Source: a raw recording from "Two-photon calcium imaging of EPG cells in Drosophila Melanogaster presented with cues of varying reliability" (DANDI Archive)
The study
The authors image EPG neurons, the head-direction (compass) cells of the Drosophila central complex, in head-fixed flies walking on an air-supported ball with visual and/or wind cues. They ask how cue reliability shapes the head-direction signal and how cues are combined and learned.

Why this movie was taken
It is one of many recordings, not chosen for its content. A bright stripe rotates around an adult female (60D05/GCaMP7f) in open loop, independent of her turns; its speed, direction and position are not in the file. GCaMP7f brightens with calcium, a proxy for activity. The protocerebral bridge runs across the frame; each half maps the full circle of directions. Top: fluorescence, mean of 12 planes. Bottom: same view, rise above each pixel's 20th percentile in the clip; leftover brain movement also shows there. Two-photon, 138 frames over 0 to 29.88 s (about 0.22 s each, two volumes averaged), smoothed, fixed contrast, rigid in-plane motion correction; out-of-plane movement and bleaching uncorrected. The picture may be rotated or mirrored; scale not recorded. Ball heading, sampled to 27 s: turning both ways until about 14 s, nearly constant about 15 to 20 s, then turning again.

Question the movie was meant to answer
Where along the bridge is EPG activity, and does it change over time while the stripe rotates and the fly turns or stays still?

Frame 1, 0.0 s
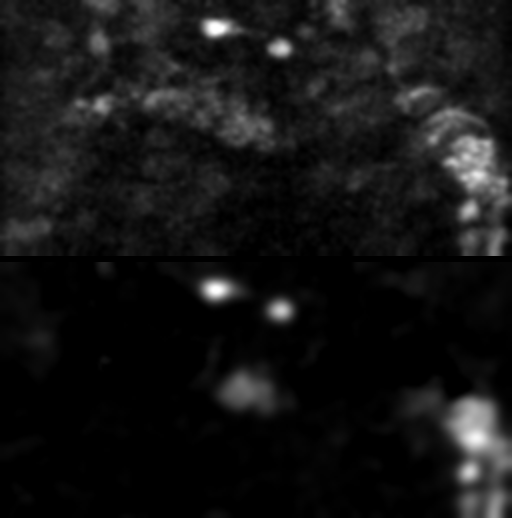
EPG neurons are the fly's compass cells. Each has dendrites in one wedge of the ellipsoid body and sends an axon to one glomerulus of the protocerebral bridge. In other work, recurrent excitation and broad inhibition hold one bump of activity in the ellipsoid body, which appears as a matching bump in each half of the bridge, because preferred headings repeat every eight glomeruli in the same order across both halves (PMC10881393). Turning signals shift the bump, while visual inputs through ring neurons anchor it. Here the stripe rotates regardless of the fly's turns, so vision and self-motion can disagree. The test is which of them, if either, the bump follows.

At the start, while the ball record has the fly turning, EPG activity is already confined to two parts of the bridge. GCaMP7f calcium is raised in glomeruli at the medial end of one half, beside the midline, and more strongly toward the lateral end of the other. The glomeruli between stay near their own baseline. This medial-lateral pairing is what two copies of one heading should give. Two compact bright spots outside the bridge are probably cell bodies or neurites of active EPG cells. The spot and streaks beyond the lateral end also open another recording of this fly, in the same place, so they come from starting the scan and are not neurons. One frame cannot show whether the bump is moving.

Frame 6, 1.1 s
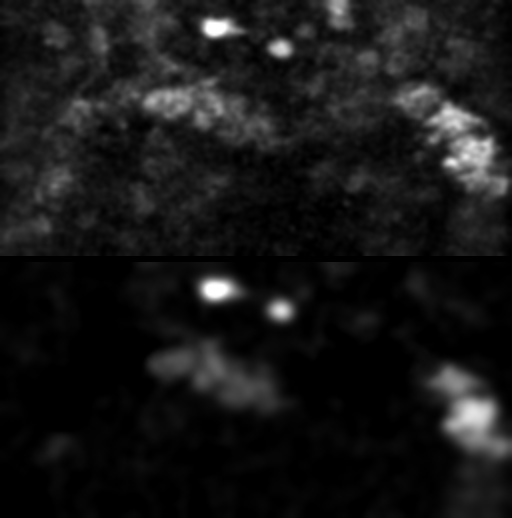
The compass bump is starting to shift along the bridge, in step in both halves. For about the first 0.4 s, activity stays in the starting glomeruli. By 0.7 s calcium rises in the next glomeruli on the same side of each bump: laterally in the half with the medial bump, and medially in the other. By 1.1 s it is stronger there, and the first half has recruited a patch farther out. Opposite directions relative to the midline are the same direction along the two parallel maps, which supports one heading signal.

The starting glomeruli remain active, dimming in the first half, so the bump has widened more than moved: its centre has shifted by only about 25 to 30 degrees of heading. Slow calcium and GCaMP decay probably leaves a trail behind it. The ball turned about 104 degrees in the first second, so if turning pushes the bump it does so with low gain, or the rotating stripe opposes it. This interval cannot separate the two.

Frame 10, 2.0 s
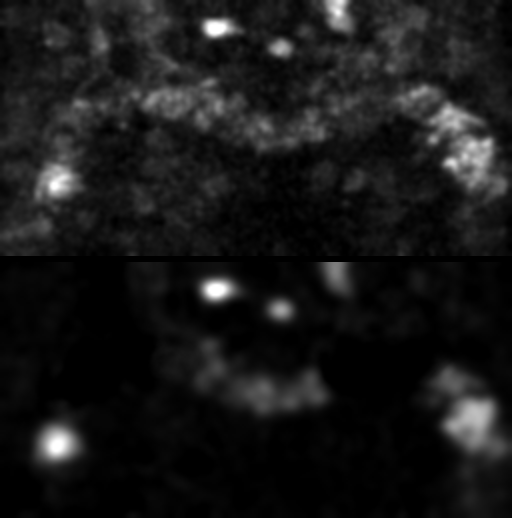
The compass bump turns back and wraps around the end of its map. Until 1.3 s it keeps its earlier course: calcium peaks in the newly recruited mid-bridge patch of the first half and in the medial part of the second half's bump. Both then fade, the patch to about a quarter of its peak by 2.0 s, while activity holds beside the midline in the first half and laterally in the second.

From about 1.5 s the first half's lateral glomerulus brightens steadily, and by 1.7 s the second half's medial glomeruli join. Because each half maps a full circle, leaving the medial end means re-entering at the lateral end, and vice versa, so these paired recruitments fit one heading signal sliding past the seam. The ball record gives no matching turn reversal: between 1 and 2 s the fly turned a further 21 degrees the same way as before. The stripe, or a brief turn hidden by the one-second sampling, could drive the bump's return.

A compact spot beyond the bridge brightens as another dims, probably somata or neurites of different EPG cells entering and leaving the bump.

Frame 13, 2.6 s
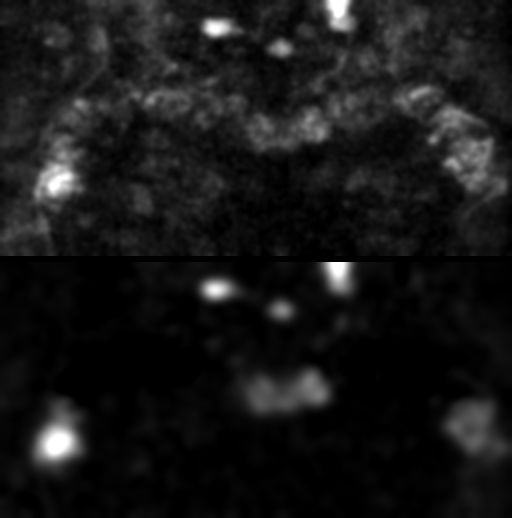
The compass bump continues past the seam of its map in the same direction, and the newly entered headings now dominate. In the first half, calcium keeps rising in the lateral glomerulus and weakly recruits its inner neighbour; in the second half, the glomeruli beside the midline strengthen. The old position empties from its trailing edge. The remnant of the mid-bridge patch and the inner part of the second half's lateral bump fall to near baseline by 2.2 s, while the outermost part dims more gradually.

Activity now spans the midline, but this is not one local bump: the two flanking groups sit at opposite ends of their maps, adjacent only because heading is circular. Their joint activity probably reflects a bump straddling the seam, plus slow calcium decay behind it.

A compact source beyond the bridge keeps brightening as a faint process between it and the second half's medial glomeruli appears, favouring an EPG soma or neurite joining the bump. The driver, turning or stripe, remains unresolved.

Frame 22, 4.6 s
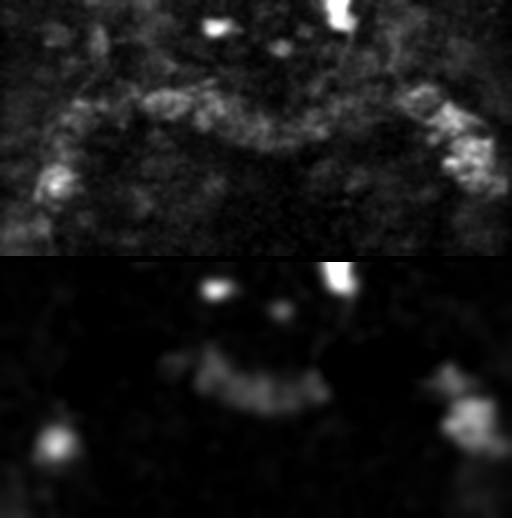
The compass bump stops at the seam of its map and swings back toward the headings it had left. Until about 4.1 s it holds, straddling the seam, with only slight dimming of the first half's lateral glomerulus. By 4.4 s calcium falls there and in the second half's glomeruli beside the midline. Meanwhile the second half's lateral bump strengthens and by 4.6 s has recruited its inner neighbour, while in the first half activity spreads from the midline into the mid-bridge glomeruli. These paired shifts run the same way along both maps, again supporting one heading signal, now reversed by about 30 degrees.

The second half's lateral activity never fully emptied, so the earlier excursion was probably a partial crossing. The ball record has the fly turning one way throughout, by 54 degrees between 3 and 4 s and 77 in the next second. The swing goes the same way along the map as the first shift, which also came during turning in that direction. That fits turning as the driver, but the stripe's direction is unknown, so vision is not excluded.

The bright compact source beyond the bridge does not dim with the second half's medial glomeruli. That weakens its assignment to them, although somatic calcium can lag and the signal is saturated.

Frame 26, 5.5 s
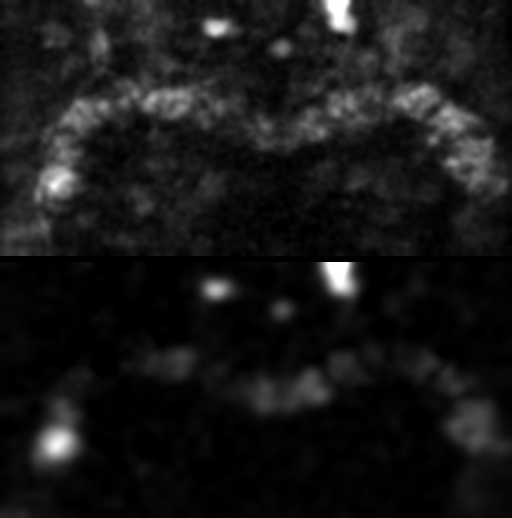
The compass signal becomes weaker and broader, with its balance tipping back across the seam. Until about 4.8 s the pattern holds. The second half's lateral bump then fades steadily, as do the first half's glomeruli just outside the midline. From about 5.0 s the first half's lateral glomerulus brightens and its inner neighbour joins; by 5.5 s activity in the second half has spread from its medial glomeruli to the next ones outward. These matching changes fit one heading signal crossing the seam again, so the swing back reported at 4.6 s was short-lived.

Weak activity also appears on the opposite flank, in the mid-bridge glomeruli of both halves, at roughly matching map positions. The bump is therefore not simply sliding. Weaker or conflicting visual and self-motion drive could let it spread, or averaging and slow calcium decay could blur a fast movement. The compact sources outside the bridge barely change, which argues against a field-wide intensity shift.

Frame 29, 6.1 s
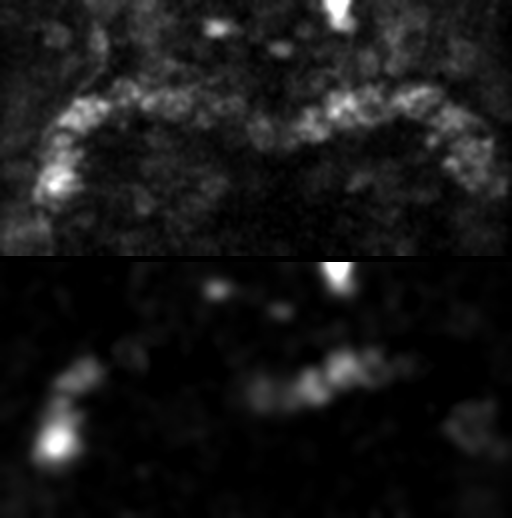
The compass signal regains a compact bump and clears the seam, moving onto headings beyond it. The weak activity on the opposite flank weakens from 5.7 s and is nearly gone from the mid-bridge glomeruli of both halves by 5.9 s, so the broadening noted at 5.5 s was brief, not a lasting second bump. Broad inhibition may have suppressed it as one location won, though a fast movement blurred by averaging remains possible.

Calcium then builds at the leading edge. In the second half, the peak moves outward from the most medial glomeruli to the next ones by 6.1 s, while in the first half the inner neighbours of the lateral glomerulus brighten. At the trailing edge, the second half's lateral glomeruli and the first half's beside the midline dim more gradually, as slow calcium decay would produce. The first half's lateral glomerulus remains its brightest, so the copies match in direction but not exactly in profile. The ball record has the fly turning back by about 64 degrees between 5 and 6 s, so a turn reversal could drive this advance; stripe motion could too.

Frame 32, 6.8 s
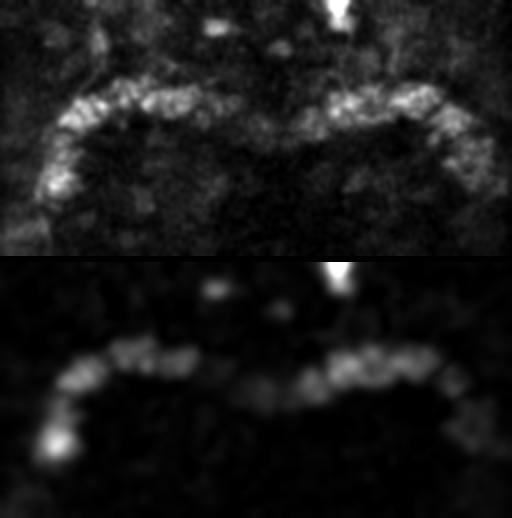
The compass bump resumes its course away from the seam and pushes into the middle of its map. It barely changes until 6.3 s. By 6.5 s calcium rises in the mid-bridge glomeruli of the first half, and by 6.8 s it is stronger there. In step, the second half extends its activity outward from the near-medial glomeruli into the mid-bridge. Inward in one half and outward in the other is the same direction on both maps, so one heading signal still fits.

Behind it, the first half's lateral glomerulus and the second half's glomeruli beside the midline dim, and the second half's lateral remnant lingers. The old positions empty more slowly than new ones fill, so the bump looks wide, probably because calcium decays slowly. Two first-half mid-bridge glomeruli appear together rather than in sequence, suggesting a quick advance relative to the 0.22 s sampling, or a partial jump.

The bump keeps this course although the fly's net turning has reversed: about 64 degrees one way between 5 and 6 s, then 108 the other way between 6 and 7 s. Turning alone therefore does not set its direction here, which makes the stripe or internal dynamics more likely contributors.

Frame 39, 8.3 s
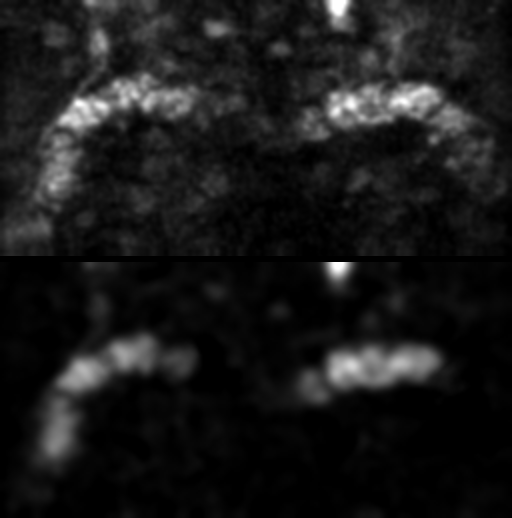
The compass bump creeps forward a little more, then stops and consolidates in the middle of its map. Its centre advances by about 30 degrees until 7.6 s and then holds to 8.3 s. In the second half, the mid-bridge glomeruli reached by 6.8 s strengthen steadily, without activity passing farther outward. In the first half, the outer mid-bridge glomeruli also brighten, while the innermost recruited one strengthens briefly and then weakens. The leading edge therefore stays put, and the centre shifts mainly because the rear drains.

Behind the bump, the second half's weak lateral remnant is nearly gone by 7.4 s and its activity beside the midline keeps fading. The first half's lateral glomerulus dims more slowly and falls below the outer mid-bridge ones from about 7.2 s. The two profiles now match better, supporting one heading signal, with broad inhibition and slow calcium decay probably clearing the old positions.

One compact source beyond the bridge dims while a thin process reaching the first half's outer glomeruli brightens faintly, perhaps different EPG neurites changing with the bump. Whether turning or the stripe holds it here is unresolved.

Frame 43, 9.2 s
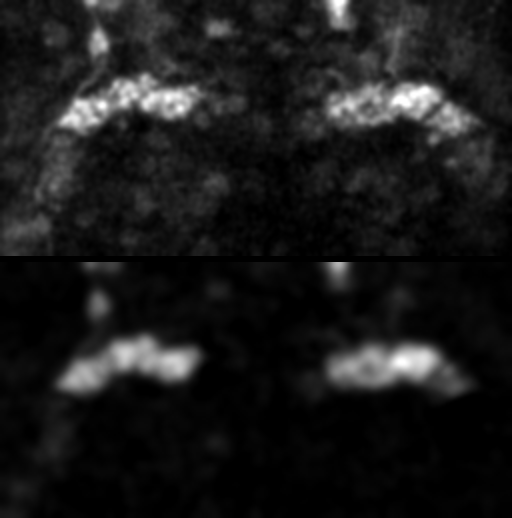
The compass bump ends its pause and takes another step in the same direction, of about one glomerulus (45 degrees). Until 8.7 s it mostly holds in mid-map, while the trailing glomeruli, lateral in the first half and near-medial in the second, start to fade. Between 8.7 and 8.9 s, calcium jumps in the first half's innermost mid-bridge glomerulus, which had been weak, and by 9.2 s it is among that half's brightest. In step, the second half's peak moves to its outer mid-bridge glomeruli, and the next one outward joins. Inward and outward are again the same direction on the two maps, supporting one heading signal.

The leading edge fills within one or two frames, whereas the first half's lateral glomerulus takes most of a second to near baseline, as slow calcium decay would produce. The fly turned about 85 degrees between 7 and 8 s and 41 in the same direction over the next second, so a lull in turning could explain the pause, but the ball record is too coarse to time it; visual drive briefly opposing the bump is another possibility.

Beyond the bridge, a swelling on the thin process reaching the first half brightens late, probably an EPG neurite or soma joining the bump.

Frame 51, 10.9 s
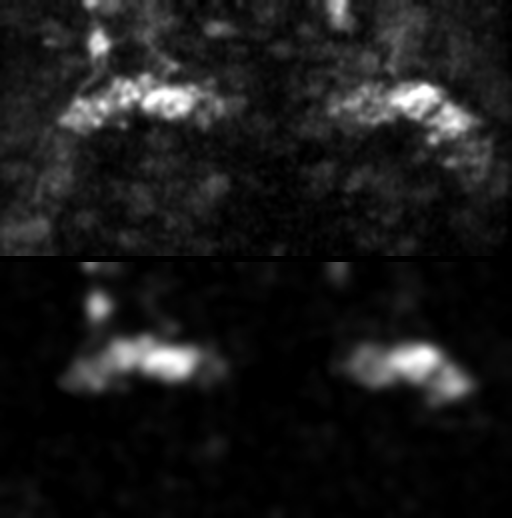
The compass bump creeps onward in the same direction, filling more at its leading edge while its rear drains. In the first half, calcium rises in the innermost mid-bridge glomerulus, now that half's clear peak. By 9.8 s its neighbour toward the midline joins weakly, while the outer glomeruli dim. In step, the second half's lateral glomerulus strengthens next to a steady outer mid-bridge peak, as its inner, near-medial glomeruli fade. This is again one direction on both maps.

The advance is not smooth. Around 10.3 to 10.5 s both leading edges weaken while both trailing edges brighten, then the pattern recovers by 10.9 s. Because calcium moves between the flanks in both halves, this is a backward wobble of the bump by about 30 degrees rather than a loss of focus.

The net drift is about 50 degrees, while the fly turned through roughly 200 degrees between 9 and 11 s, all one way. If turning drives the drift, it does so with low gain; the stripe could be holding the bump back or moving it.

The compact source beyond the second half dims overall as that half's near-medial glomeruli empty. This partly restores the link doubted at 4.6 s, if its calcium lags. The swelling on the first half's process brightens while the outer glomeruli it reaches fade, so it too may lag, or belong to another EPG cell.

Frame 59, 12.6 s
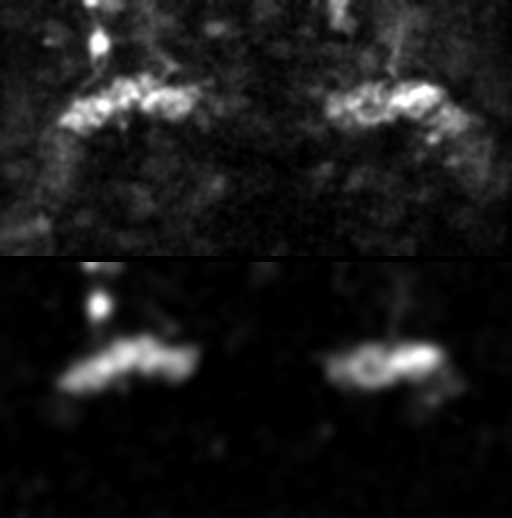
The compass bump stops advancing and rocks back toward the headings it had just passed, in two swings. After holding to about 11.3 s, calcium rises by 11.6 s in the first half's outer glomeruli and in the second half's near-medial ones, and by 11.8 s the leading glomeruli of both halves have dimmed. By 12.2 s the leading glomeruli recover and the trailing ones fade, so the first retreat, of about 35 degrees, is undone. A second, larger one follows: by 12.6 s the first half's innermost mid-bridge peak falls and the second half's lateral glomerulus loses more than half its signal. Each swing runs the same direction on both maps, so one heading signal still fits.

By 12.6 s activity is nearly even across the first half's outer and mid-bridge glomeruli, whereas the second half still peaks in its outer mid-bridge. The flanks move more than the core, each swing spanning about one glomerulus.

The ball record shows no clear turn reversal to match: the fly turned a further 57 degrees the same way between 11 and 12 s, then almost nothing by 13 s. Slowing of the turn, or stripe motion, could let the bump fall back, but brief turns within a second would not be seen.

The swelling on the first half's process brightens from 11.8 s, after the outer glomeruli it reaches begin rising, which supports an EPG neurite or soma whose calcium lags.

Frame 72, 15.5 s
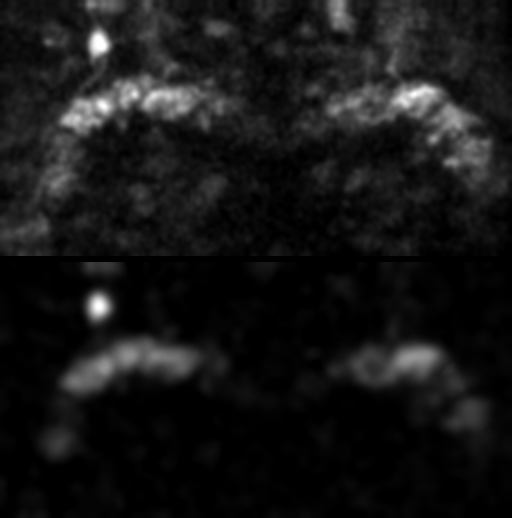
The compass bump loses strength and spreads as the fly stops turning. It first slips slightly farther back, until about 13.3 s, then steps forward by about 45 degrees between 13.3 and 13.7 s: calcium rises in the first half's glomerulus toward the midline and in the second half's lateral glomerulus, so the retreat seen at 12.6 s was brief.

From about 14.6 s the main peaks in both halves dim steadily without moving away, and from 15.0 s weak calcium appears at the far lateral end of each half. In the second half this lies beyond the leading edge. In the first, it lies across the seam, and the mirror-symmetric pairing is not what one sliding bump predicts.

The fading coincides with the ball heading becoming nearly constant. In other work, EPG bump amplitude rises and falls with the fly's rotational speed, partly through dopamine from ExR2 neurons (PMC9729112), so loss of turning-related drive is a plausible cause. Out-of-plane movement could also bring in both lateral ends. The stripe's contribution is unknown.

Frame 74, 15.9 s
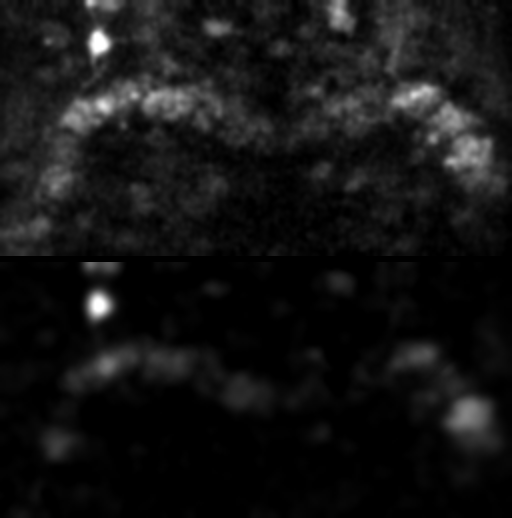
The compass signal is relocating rather than just fading: activity builds at distant headings, most simply reached by going on in the same direction, while the old position empties. In the second half, calcium climbs in the lateral glomerulus over both frame steps, making it that half's peak. The near-medial glomeruli drop to near baseline and the outer mid-bridge one dims. In step, the first half's mid-bridge glomeruli fade and a weak patch appears beside the midline by 15.9 s. Glomeruli between old and new peaks do not brighten on the way in either half, so this resembles a jump more than a slide, with slow calcium decay leaving the old peak visible. The first half's lateral patch barely changes and remains unexplained.

Ball heading is nearly constant here, so executed turning is an unlikely driver. The rotating stripe, acting through ring neurons, becomes more plausible, though internal drift or an unexecuted turn command could also do it.

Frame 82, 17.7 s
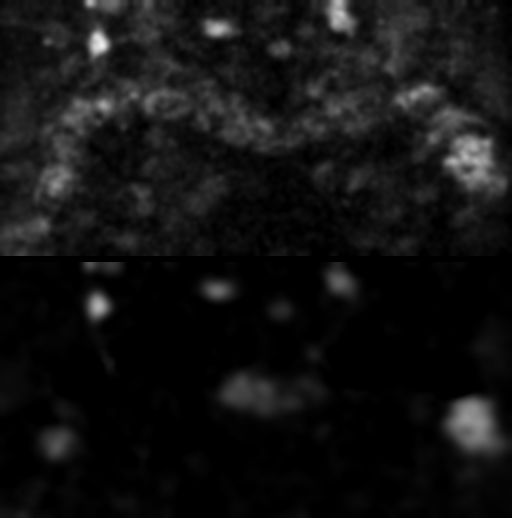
The compass bump completes its relocation and settles astride the seam, while the fly's ball heading stays nearly constant. The transfer is not steady. Until about 16.8 s the old mid-bridge headings persist, and the second half's lateral glomerulus and the first half's medial patch weaken briefly. Around 16.6 to 17.0 s weak calcium is spread along almost the whole bridge, so for about half a second the activity hardly specifies a heading at all. Then, between 17.0 and 17.7 s, mid-bridge calcium drops to near baseline in both halves, while the lateral and medial sites strengthen together and the bump is compact again. This looks like competition resolved by broad inhibition, though slow calcium decay also prolongs the old peak.

Weaker activity in the first half's lateral glomerulus now has a partner in the second half's innermost glomeruli, across the seam. That offers an explanation for the unexplained patch: the bump's leading edge.

The swelling near the first half dims as mid-bridge empties, while compact sources above the medial bridge brighten, probably EPG somata or neurites tuned near the seam. With little executed turning, the stripe is a plausible driver, but internal drift remains possible.

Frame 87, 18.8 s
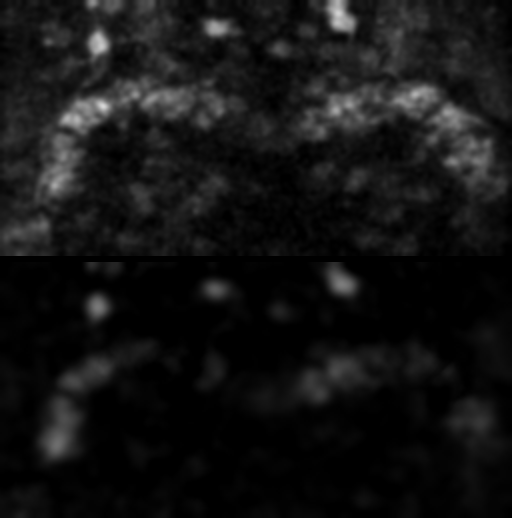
The compass bump slides off the seam and onward in the same direction, at about 60 degrees per second, although the ball record still shows a nearly constant heading. Until 18.1 s it straddles the seam: the first half's lateral glomerulus brightens while the second half's lateral one begins to dim. By 18.3 s the first half recruits glomeruli inward from its lateral end, and the second half's medial activity moves to the next glomeruli outward, spreading weakly farther by 18.8 s. This confirms the leading edge proposed at 17.7 s. Behind it, the first half's medial patch is nearly gone and the second half's lateral remnant fades gradually.

Continued one-way travel without executed turning strengthens the case for the stripe acting through ring neurons, though internal drift or an unexecuted turn command remains possible.

The bump is wide, with its trailing part still active. A weak, separate patch also appears in the first half's inner mid-bridge by about 18.5 s. Weaker drive to the compass network while the fly is not turning could leave such stray activity, but its identity is unresolved; the ball record reports turning only, so it does not show whether the fly stands still.

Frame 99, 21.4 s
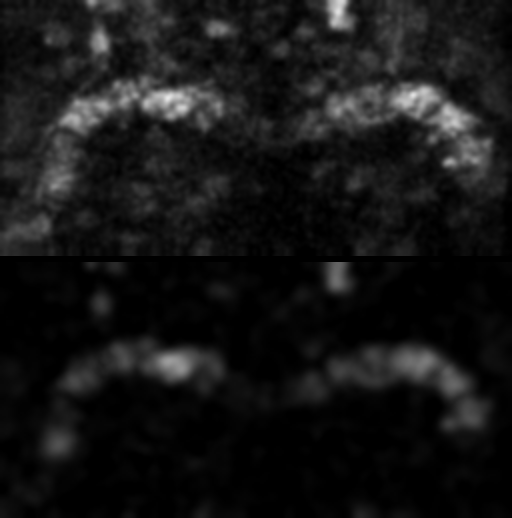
The compass bump spreads forward, falls back and sharpens, then leaps into mid-map. By 19.6 s weak activity extends from the first half's lateral end into its mid-bridge, and from the second half's near-medial glomeruli outward. By 20.1 s these forward parts dim in both halves while the first half's lateral glomerulus brightens strongly through 20.5 s, a retreat of about 30 degrees. The bump spreads forward again from 20.9 s, and between 21.2 and 21.4 s calcium jumps in the first half's inner mid-bridge and in the second half's outer mid-bridge and lateral glomeruli, a forward shift of roughly two to three glomeruli in one frame step. The first half's fading lateral signal probably reflects slow calcium decay.

The sharpening, at 19.8 to 20.5 s, comes before much turning: ball heading is still constant at 20 s and changes by only 12 degrees by 21 s. It therefore does not need executed turns, and the wider pattern while the fly is not turning is not fixed. What does follow the return of turning is strength, since calcium in the leading glomeruli rises sharply at 21.4 s, as turning speeds up; in other work bump amplitude grows with rotational speed (PMC9729112). The leap could follow the turn, but the stripe remains possible.

A compact source above the medial bridge dims as the second half's lateral end empties, supporting its proposed tuning near the seam.

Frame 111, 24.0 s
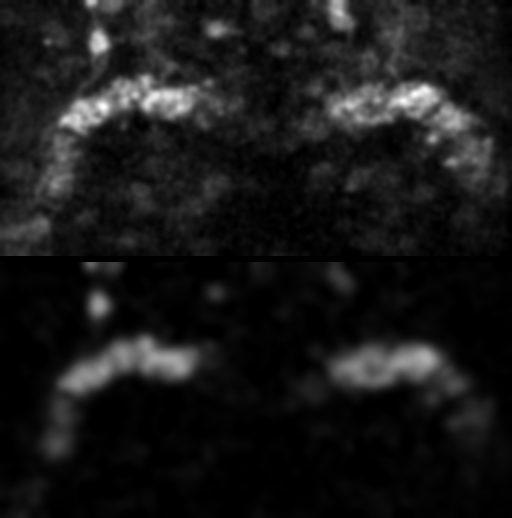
The compass bump stops making steady progress and swings back and forth around mid-map. At 21.8 s it is still forward, peaking in the first half's inner mid-bridge and in the second half's outer mid-bridge and lateral glomeruli. By 22.7 s calcium has moved outward in the first half and inward in the second, the same direction on both maps; by 23.1 s it is forward again, and by 24.0 s back. Each swing shifts the centre of activity by roughly 100 degrees, about two glomeruli, and is shared by both copies, as one heading signal should be.

The second half's lateral glomerulus dims strongly within about 0.4 s, so slow calcium decay cannot be the whole reason for the longer trails noted earlier. At 22.2 and 23.6 s activity is broader and both lateral ends are raised, perhaps because averaging blurs fast movement or the bump spreads; out-of-plane movement remains possible.

The fly is turning again, but only the second backward swing has a partner in the ball record. Between 21 and 23 s she turned 86 degrees one way, through the first swing, and between 23 and 24 s about 15 degrees back. Conflict between turning and the stripe, or turns too brief for the one-second record, could drive the rest. The swelling on the first half's process brightens as the outer glomeruli recover, supporting its link to them.

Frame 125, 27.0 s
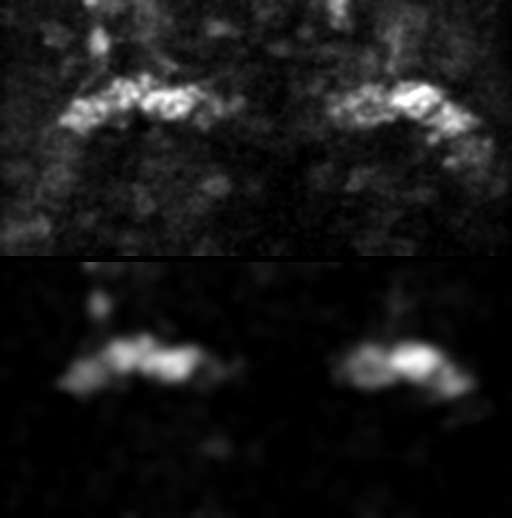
The compass bump keeps swinging around mid-map without net progress, then tightens into its most concentrated form of the interval. EPG activity shifts forward by 24.4 s, back by 25.1 s, forward at 25.5 s and back at 26.0 s. By 27.0 s it is forward again, with calcium peaking in the first half's inner mid-bridge and the second half's outer mid-bridge, and the second half's lateral glomerulus joining. Each swing spans about one glomerulus and runs the same way along both maps, so one heading signal still fits.

The raised lateral ends persist to about 24.6 s, then fade. The bump is most compact around 26.2 to 26.6 s, and by 27.0 s its peaks are strongest. Movement-related drive plus broad inhibition would sharpen the bump this way.

Oscillation without net travel is not what a steadily rotating stripe alone would impose. The ball record alternates too, by 22, 13 and 16 degrees in successive seconds from 24 s, and the last turn, opposite to the one before, accompanies the forward move to 27.0 s. This fits alternating turns better, although the bump swings farther than the ball and faster than the record can resolve, and the stripe's course is unknown. The swelling on the first half's process dims as that half's outer glomeruli weaken, supporting their link.

